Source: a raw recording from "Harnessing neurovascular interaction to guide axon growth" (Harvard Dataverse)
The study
The authors grow microvessels from human brain endothelial cells (hCMEC/D3, unlabelled) and GFP-labelled human brain vascular pericytes in a collagen/hyaluronan hydrogel inside a microfluidic device, and test their barrier function. No neurons or axons are described in this assay.

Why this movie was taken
It is one of many recordings of a barrier assay, at several stage positions per device; it was not chosen for what it shows, and a field need not contain a lumen. 4-kDa FITC-dextran is perfused through the gel, outside the vessels. The file name indicates culture without flow and names no thrombin; other recordings add 10 U/mL thrombin but are not matched pairs. Cultures are day 5 per the paper. Grey is 488 nm fluorescence: GFP (cells) and dextran (diffuse) share one channel, and regions without dye look dark. A single confocal plane, 0.82 µm/pixel, 59 frames 61.1 s apart, 0 to 59.0 min. Time 0 is the first frame; perfusion onset and pump rate are unrecorded. Images are smoothed and shrunk, with fixed contrast and gamma 0.7, and not registered, so gel or focus drift can shift cells or take them out of the plane.

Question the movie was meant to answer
How does the dextran signal change over time in the gel and in any cells or vessel lumens in this plane?

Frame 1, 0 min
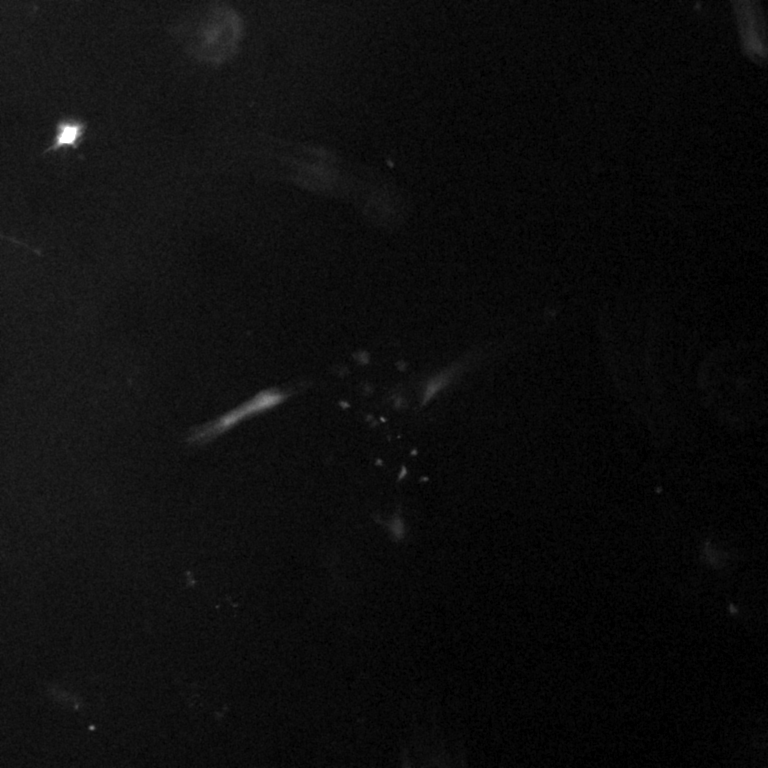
Brain endothelial cells and pericytes share a collagen/hyaluronan gel here, a small model of the blood-brain barrier. In such cultures the endothelial cells assemble into tubes and seal their borders with tight junctions, while pericytes lie along the outside and help stabilise them. The assay tests that seal from the outside in: 4-kDa dextran is small enough to diffuse readily through the hydrated gel, so an intact vessel should stay dark inside as its surroundings brighten, and a leaky one should fill.

At this moment the gel holds little dextran. The background is nearly black, only slightly brighter on the side of the compact, very bright cell, which may be the first dye arriving from there, or uneven illumination. The signal in cells is therefore mostly GFP, and probably marks pericytes: one contracted or rounded with short processes, two spindle-shaped and roughly aligned, others blurred because they lie outside the plane. The small bright specks between the spindles could be cell debris, vesicles or cut-through processes; one frame cannot say.

The spindles' alignment might follow a vessel or just gel fibres. The endothelium is unlabelled and there is no dye contrast yet, so no lumen can be identified, and barrier function cannot yet be judged.

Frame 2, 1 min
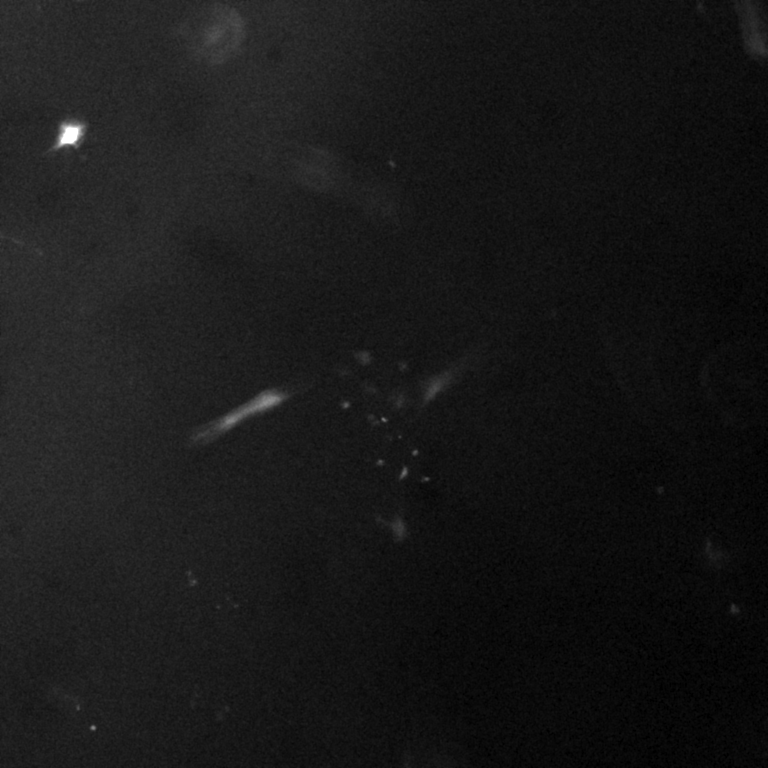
Dextran is now entering the gel. The matrix brightens most around the compact pericyte and along that side of the field, is intermediate by the first spindle, and fades toward the far side, which is still nearly black. The gel roughly doubles in brightness within a minute, which favours arriving dye over uneven illumination for the earlier faint asymmetry, though the lighting may still contribute. Dextran of this size diffuses at about 1.3–1.5 × 10⁻⁶ cm²/s in water (PMC3821608), so only about 100 µm in a minute. A rise this broad probably reflects a front that was already spread out, perhaps helped by flow through the gel.

Weak, ill-defined darker patches are beginning to show between the compact pericyte and the spindle. They could be unlabelled endothelial cells or lumens excluding dye, or simply uneven filling; the contrast is too low to tell.

The pericytes keep their shapes and their GFP. The blurred ones stand out less only because dye is brightening the gel around them. Barrier function still cannot be judged.

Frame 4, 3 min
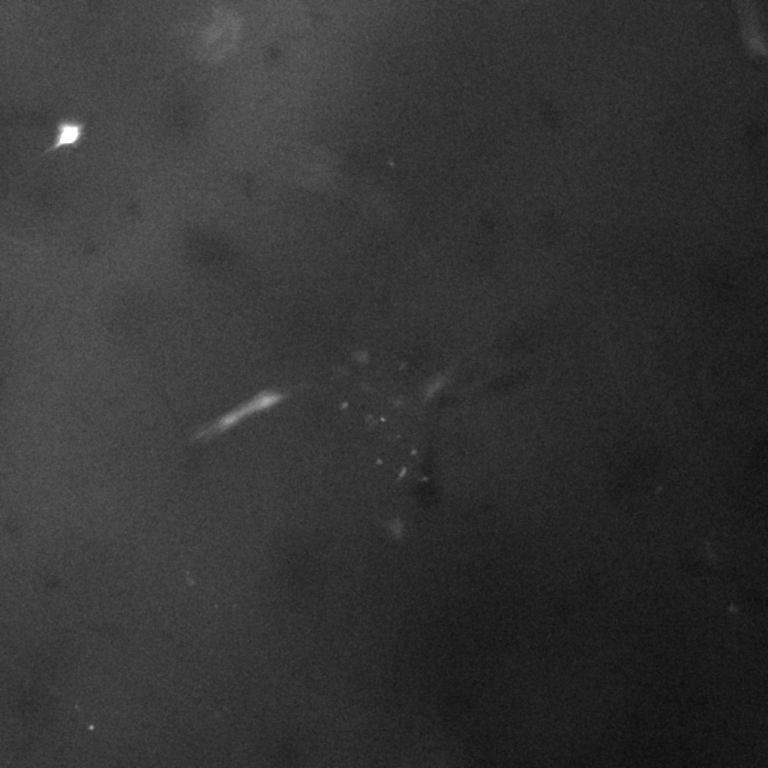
Dextran has now spread through the whole plane. The gel brightens steadily at 2 and 3 min, including the far side that was nearly black, yet stays brightest around the compact pericyte and along that side, so dye is still arriving and the gel has not equilibrated.

The rising dye is casting unlabelled structures in negative. The patch between the compact pericyte and the first spindle has stayed put and darkened relative to its surroundings, which weakens the earlier idea of uneven filling. A narrow dark streak with a wider end has appeared beside the specks, near the second spindle, and fainter patches lie beyond that spindle. These regions exclude or lag behind the dextran. They are probably endothelial cell bodies, whose membranes keep dextran out, but small closed lumens would look alike; none shows a clear wall around a dark interior.

The pericytes hold their shapes, and the fainter ones are sinking into the brighter background. Exclusion by a cell body would not by itself show a working vessel barrier.

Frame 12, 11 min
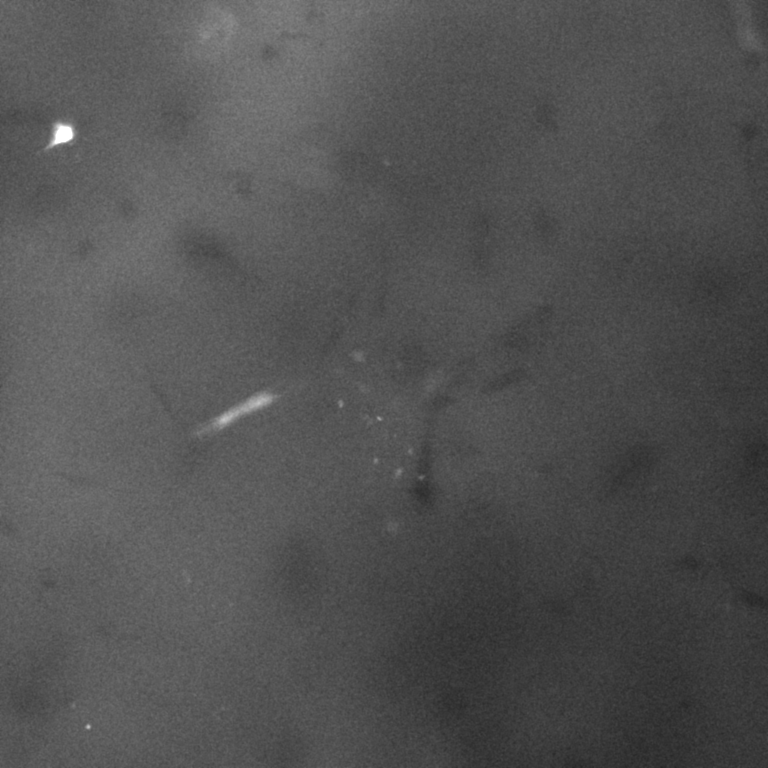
Dextran keeps loading the gel. The steep rise ended by about 4 min, and since then the matrix has brightened at a slower, nearly constant rate, with no sign yet of levelling off. The far side has gained enough to soften the gradient, but the matrix on the entry side is still nearly twice as bright, so the gel is far from even.

Against this brighter matrix, the unlabelled structures show more clearly. The dark streak by the specks now reads as a thin process rising from its wider end toward the second spindle, where short elongated dark bodies continue obliquely; a fine dark thread also lies by the first spindle. These shapes suggest elongated, branching endothelial cells or narrow cords. Free dextran should cross a cell-sized gap within seconds, so minutes of darkness favour true exclusion over lag. Intact membranes would explain it, as would sealed thin lumens, and no wall-bounded interior separates the two.

The second pericyte has almost merged into the background, more through slow focal drift than through dye: its own signal weakens while the first spindle sharpens. The compact pericyte and specks shift slightly together, which is drift, not migration.

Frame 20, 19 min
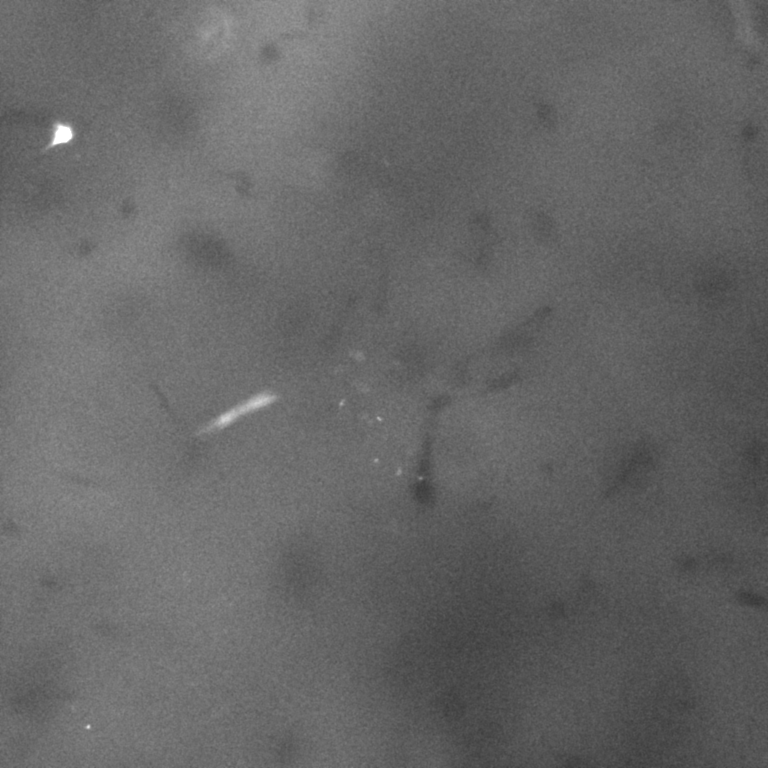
Dextran keeps accumulating at almost the same rate as before: the gel gains more than a third in brightness over these eight minutes and shows no plateau. The far side gains as much as the entry side, which softens the gradient, but the entry side is still over 40% brighter. A broad patch beyond the wide end of the dark streak brightens in proportion to its surroundings and stays just as dim relative to them. That argues against simple lag; the patch may be shaded by structures outside the plane, or be gel that holds less dye.

The unlabelled cells have not visibly filled. The streak and its wide end, the oblique bodies, the thread by the first pericyte and several small rounded bodies all stay in place and stand out more clearly as the gel brightens. Exclusion lasting this long, when free dye should cross such short distances quickly, fits intact membranes of living cells. The bodies are grey, not black, but light from dye above and below could cause that, so it does not show uptake.

Some specks fade while the streak and spindle look crisper, suggesting a slight focus shift that also helps the contrast. The pericytes show no clear contraction or migration. With no definite lumen, exclusion here still cannot be read as vessel barrier function.

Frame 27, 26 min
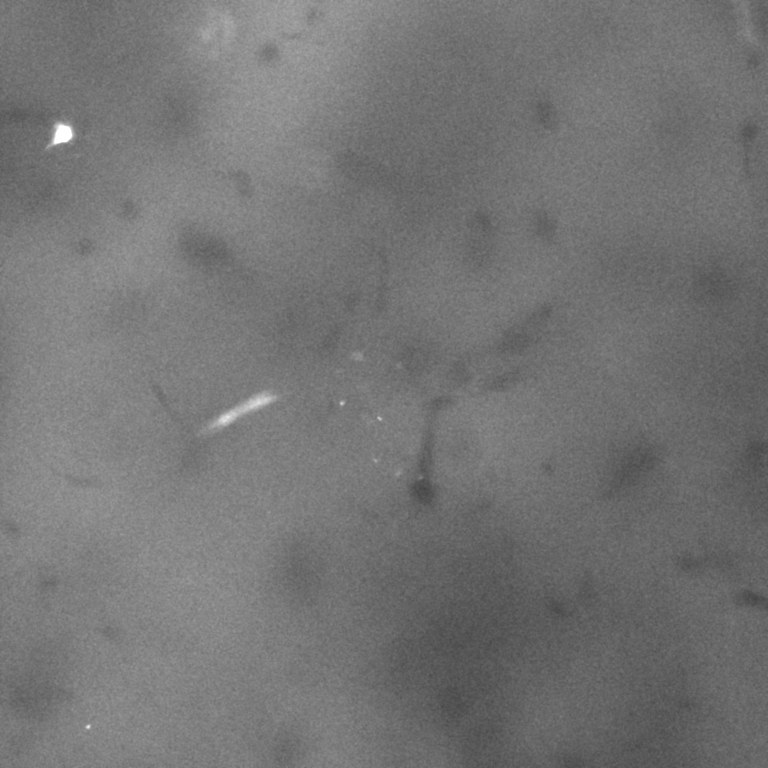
Dextran loading continues: the matrix gains about another fifth in brightness over these seven minutes, only slightly more slowly than before, so the gel has not reached a plateau. Dye supply still outruns loss, and the rise is gradual everywhere, with no new front. The far side catches up a little more but remains dimmer, so the entry gradient persists. On top of it lies a fixed unevenness: gel around the compact pericyte is dimmer than its neighbourhood although dye came from that side, and the broad patch beyond the streak's wide end keeps the same relative depth. Simple lag should have been fading by now, so shading by out-of-plane cells, or gel that holds less dye, becomes the likelier explanation for that patch.

The unlabelled cells still exclude dextran. The streak, the oblique bodies and the thread by the spindle-shaped pericyte keep their positions and stay dark, and a rounded body near the far edge now shows a thin trailing process, probably revealed by slightly better focus, not new growth. Continued exclusion supports intact membranes. The pericytes neither contract nor migrate visibly, and no wall-bounded lumen appears, so vessel permeability remains untested here.

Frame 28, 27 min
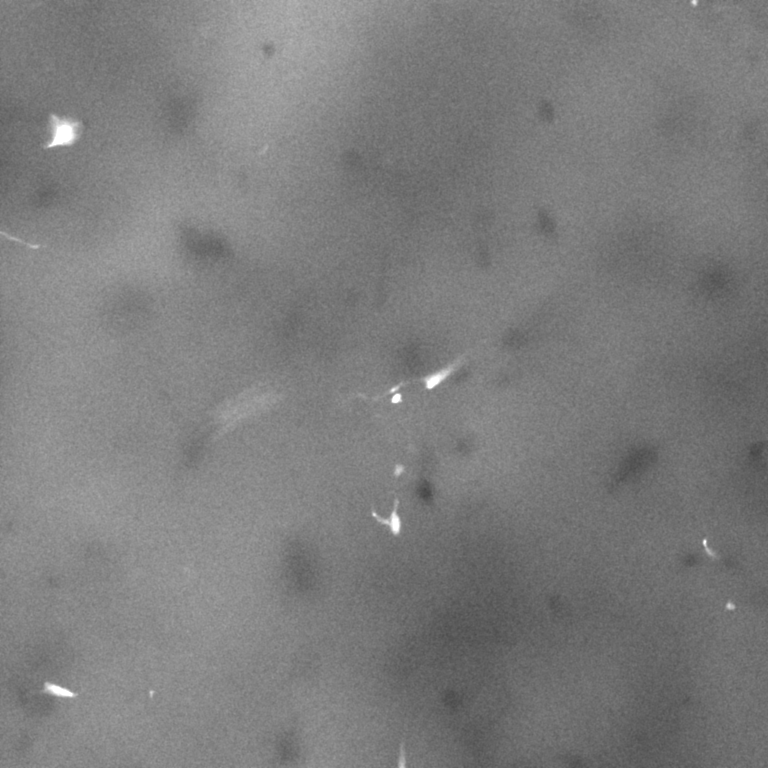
The focal plane has jumped to a different depth, so these cells did not suddenly appear or move. Within one minute the spindle-shaped pericyte blurs away while sharp GFP-bright cells, probably pericytes, come into view across the whole field, far too fast and too synchronised for migration or new GFP expression. The gel brightens by about a tenth in this single step, several times the minute-to-minute rise before it, so most of that gain probably reflects the new depth rather than a surge of dextran.

The new plane shows pericytes with slender processes. The elongated one lies exactly where the second spindle was blurred at 0 min, and the small branched one by the dark streak where another blurred spot lay, so both are probably cells already present, now in focus. One faint speck lies where a brighter spot now sits above that branched cell, so at least some specks were probably pericyte processes or bodies cut near their edge, rather than debris.

The streak's thin process has almost vanished but its wide end stays dark, so this unlabelled cell body spans both depths, as do the larger dark bodies. Its dextran exclusion continues, but there is still no definite lumen, and vanished dark structures must not be read as leakage.

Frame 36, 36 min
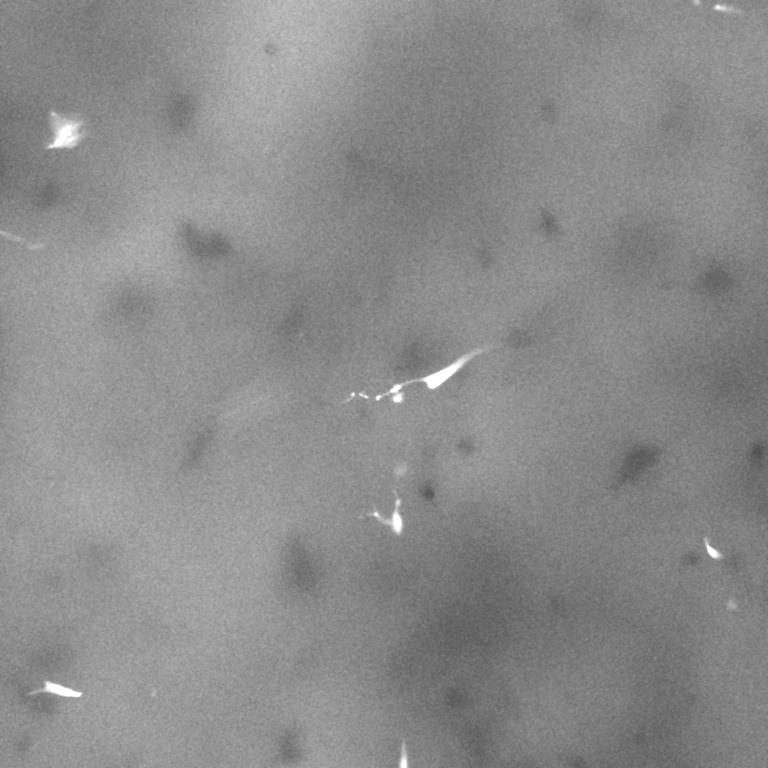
Dextran is still accumulating at this depth: the gel gains nearly a fifth in brightness since the focus jump, on both sides of the field and proportionally somewhat more on the far side, and no front crosses the plane. The broad dim patch keeps the same relative depth, still favouring shading or poorly filled gel over simple lag.

The pericytes seem to extend, but probably only more of each enters the plane. The elongated one doubles in apparent length, from about 60 to 120 µm, the branched one shows longer arms and the small one near the far edge fills out. Meanwhile the blurred first spindle and the speck above the branched cell fade, and the compact pericyte's bright core gives way to a spiky outline. Gains and losses together, gradual across distant cells, indicate slow focal drift after the jump, although slight process movement cannot be excluded. The elongated pericyte's thin process now reads as a string of beads, either swellings or a fibre weaving through the plane, which strengthens the link between specks and processes.

The unlabelled bodies still exclude dextran. The tapered one on the far side stays dark, consistent with intact membranes, but no walled lumen appears, so barrier function remains untested.

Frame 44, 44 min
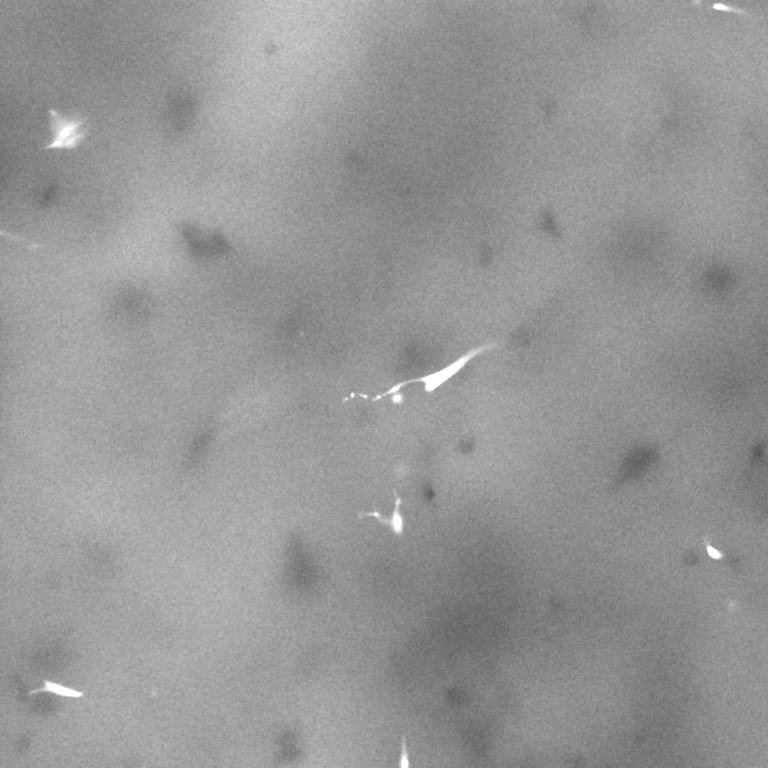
The gel keeps taking up dextran, more slowly: it gains about a tenth in brightness over these eight minutes. Both sides rise, the far side slightly more, so the gradient flattens further while the broad dim patch persists unchanged. Supply therefore still exceeds loss, but the gel has been strongly loaded for long enough that a small space open to it should have filled along with it.

The unlabelled bodies still keep dextran out. The tapered and lobed ones hold their outlines and contrast, which fits intact membranes, though some could be pericytes without visible GFP as well as endothelial cells.

The pericytes stay in place. Part of the elongated cell's beaded process now looks continuous, favouring a fibre weaving through the plane over fixed swellings there, while one round bead stays separate beside it, perhaps a bleb or another process cut across. The small pericyte near the far edge looks rounder, its fine tip fainter. Retraction is possible, but other structures fade or sharpen over the same minutes, so continued slow focal drift is likelier.

No walled lumen appears, so vessel barrier function remains untested.

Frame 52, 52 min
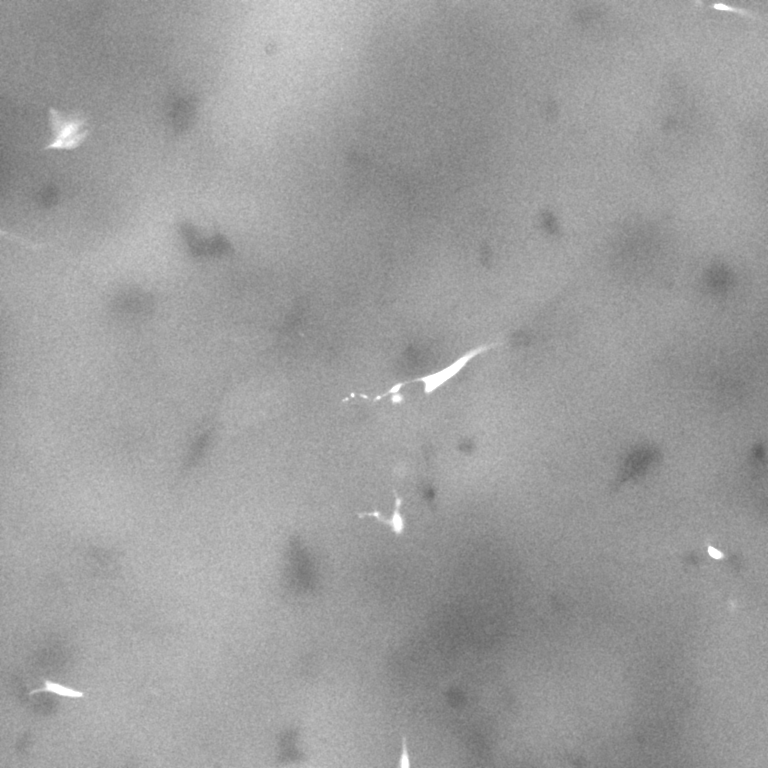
The gel is still gaining dextran, but the rise is tapering: these eight minutes add about 7%, a little more on the far side, and no front crosses the plane. Loading is approaching steady state without having reached it. The broad dim patch persists with the same relative depth, so slow filling is an even less likely cause than shading or gel that holds less dye.

The unlabelled cells still exclude dextran. The lobed and tapered bodies keep their positions and contrast, as expected if their membranes remain intact, although steady darkness alone cannot distinguish a cell from a small sealed lumen.

The pericytes neither migrate nor contract clearly. The small one near the far edge has lost more of its fine tip, while its body stays bright. Slight retraction is possible, but the speck above the branched cell also fades a little, which fits continued slow focal drift better.

Without a walled lumen, vessel permeability remains untested.

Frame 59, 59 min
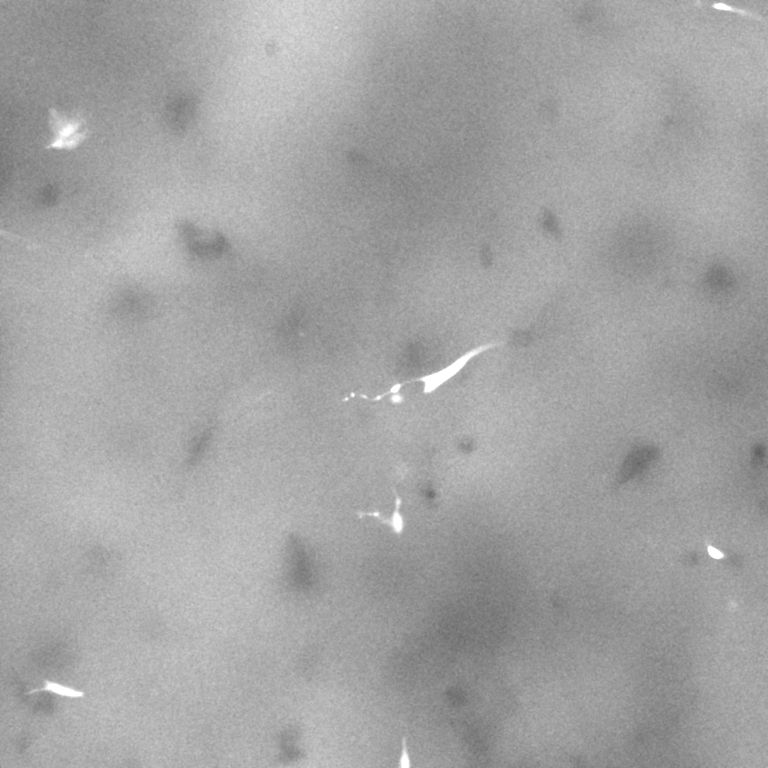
The cells did not visibly change over these last seven minutes, while the gel kept gaining dextran: it brightens about another 6%, with no front, and the broad dim patch persists. The rise is slow but has not stopped, so supply still exceeds loss when the movie ends.

The unlabelled bodies remain dark with the same outlines. The lobed and tapered ones can be followed in place, at both depths, since about 3 min, so they have excluded dextran for almost an hour. Dead or permeabilised cells would be expected to fill in that time, so most are probably living cells with intact membranes. Elsewhere hCMEC/D3 layers passed even 10-kDa dextran at about 15 × 10⁻⁶ cm/s (PMC6584314); at that rate a cell-sized lumen would fill within minutes, so closed lumens of ordinary hCMEC/D3 tightness are less likely. No bright vesicles clearly build up inside the bodies, but slow endocytic uptake could be too faint to see here. The pericytes keep their bodies and processes in place, with no sign of contraction.

In this plane, then, dextran loaded the gel steeply until about 4 min and kept accumulating ever more slowly to the end, while cell-sized bodies stayed dark. With no identifiable lumen, this field shows exclusion by cells, probably, and does not measure the vessel barrier.

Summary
This model lets brain endothelial cells and pericytes organise in a gel; tight junctions should keep dextran outside any sealed vessel. At 0 min the gel held little dye, and GFP marked probable pericytes. Dextran then entered most strongly from the compact pericyte's side and crossed the plane by 3 min. It loaded steeply until about 4 min and kept accumulating to the end, ever more slowly but without reaching a plateau. The entry gradient flattened: the near side was about six times brighter than the far side at 0 min, 1.3 times at 26 min and 1.1 times at 59 min. As the gel brightened, unlabelled bodies and thin processes appeared in negative. They were probably endothelial cells, although pericytes without visible GFP or small sealed lumens could look alike. At 27 min the focus jumped to another depth, bringing into view cells that had mostly been blurred at 0 min; this was not migration or new GFP expression. The larger dark bodies span both depths and stayed dark from about 3 to 59 min, beside loaded gel, which favours living cells with intact membranes. Pericytes showed no clear migration or contraction, though focal drift limits judgement of fine processes.

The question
The movie answers this partly. For the gel it is clear: the signal rises from nearly black at 0 min and is still rising at 59 min. With the display gamma undone, it gains about 65% between 11 and 26 min and about another 50% between 27 and 59 min in the new plane, slowing to about 6% over the last seven minutes. The focus jump adds a step of about a tenth, so the two parts do not form one quantitative curve. For cells, the dark bodies keep a nearly constant brightness relative to the gel within each plane, which shows persistent exclusion and no progressive filling; their grey level may come from dye above and below, so uptake cannot be measured. GFP hides any dye in pericytes. For lumens it gives no answer: none is identifiable, so vessel permeability is untested. Small closed lumens of ordinary hCMEC/D3 tightness would probably have filled (compare PMC6584314), which makes cells the likelier reading of the dark bodies.

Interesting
1. Small pericytes near the far edge and in the opposite lower corner lie beside dark bodies (44 and 59 min). This could be pericyte–endothelial contact, or chance overlap. Confidence is low. Endothelial labelling (CD31) with z-stacks, plus N-cadherin staining, would test it.

2. The elongated pericyte's thin process looks beaded, with a round bead beside it (44 and 59 min). Swellings could indicate stress or retraction, but a fibre weaving through the plane would look similar. The appearance is clear, its cause uncertain. Fast z-stacks with a membrane dye and a viability marker would separate these.

3. The lobed dark body looks like a crescent around a grey notch, clearest at 59 min. It may be a curved cell or cell pair around a pocket open to the gel, perhaps an early step in lumen formation. Confidence is low, because focus changes its outline. Three-dimensional imaging with endothelial, junction (ZO-1) and apical (podocalyxin) markers would tell.

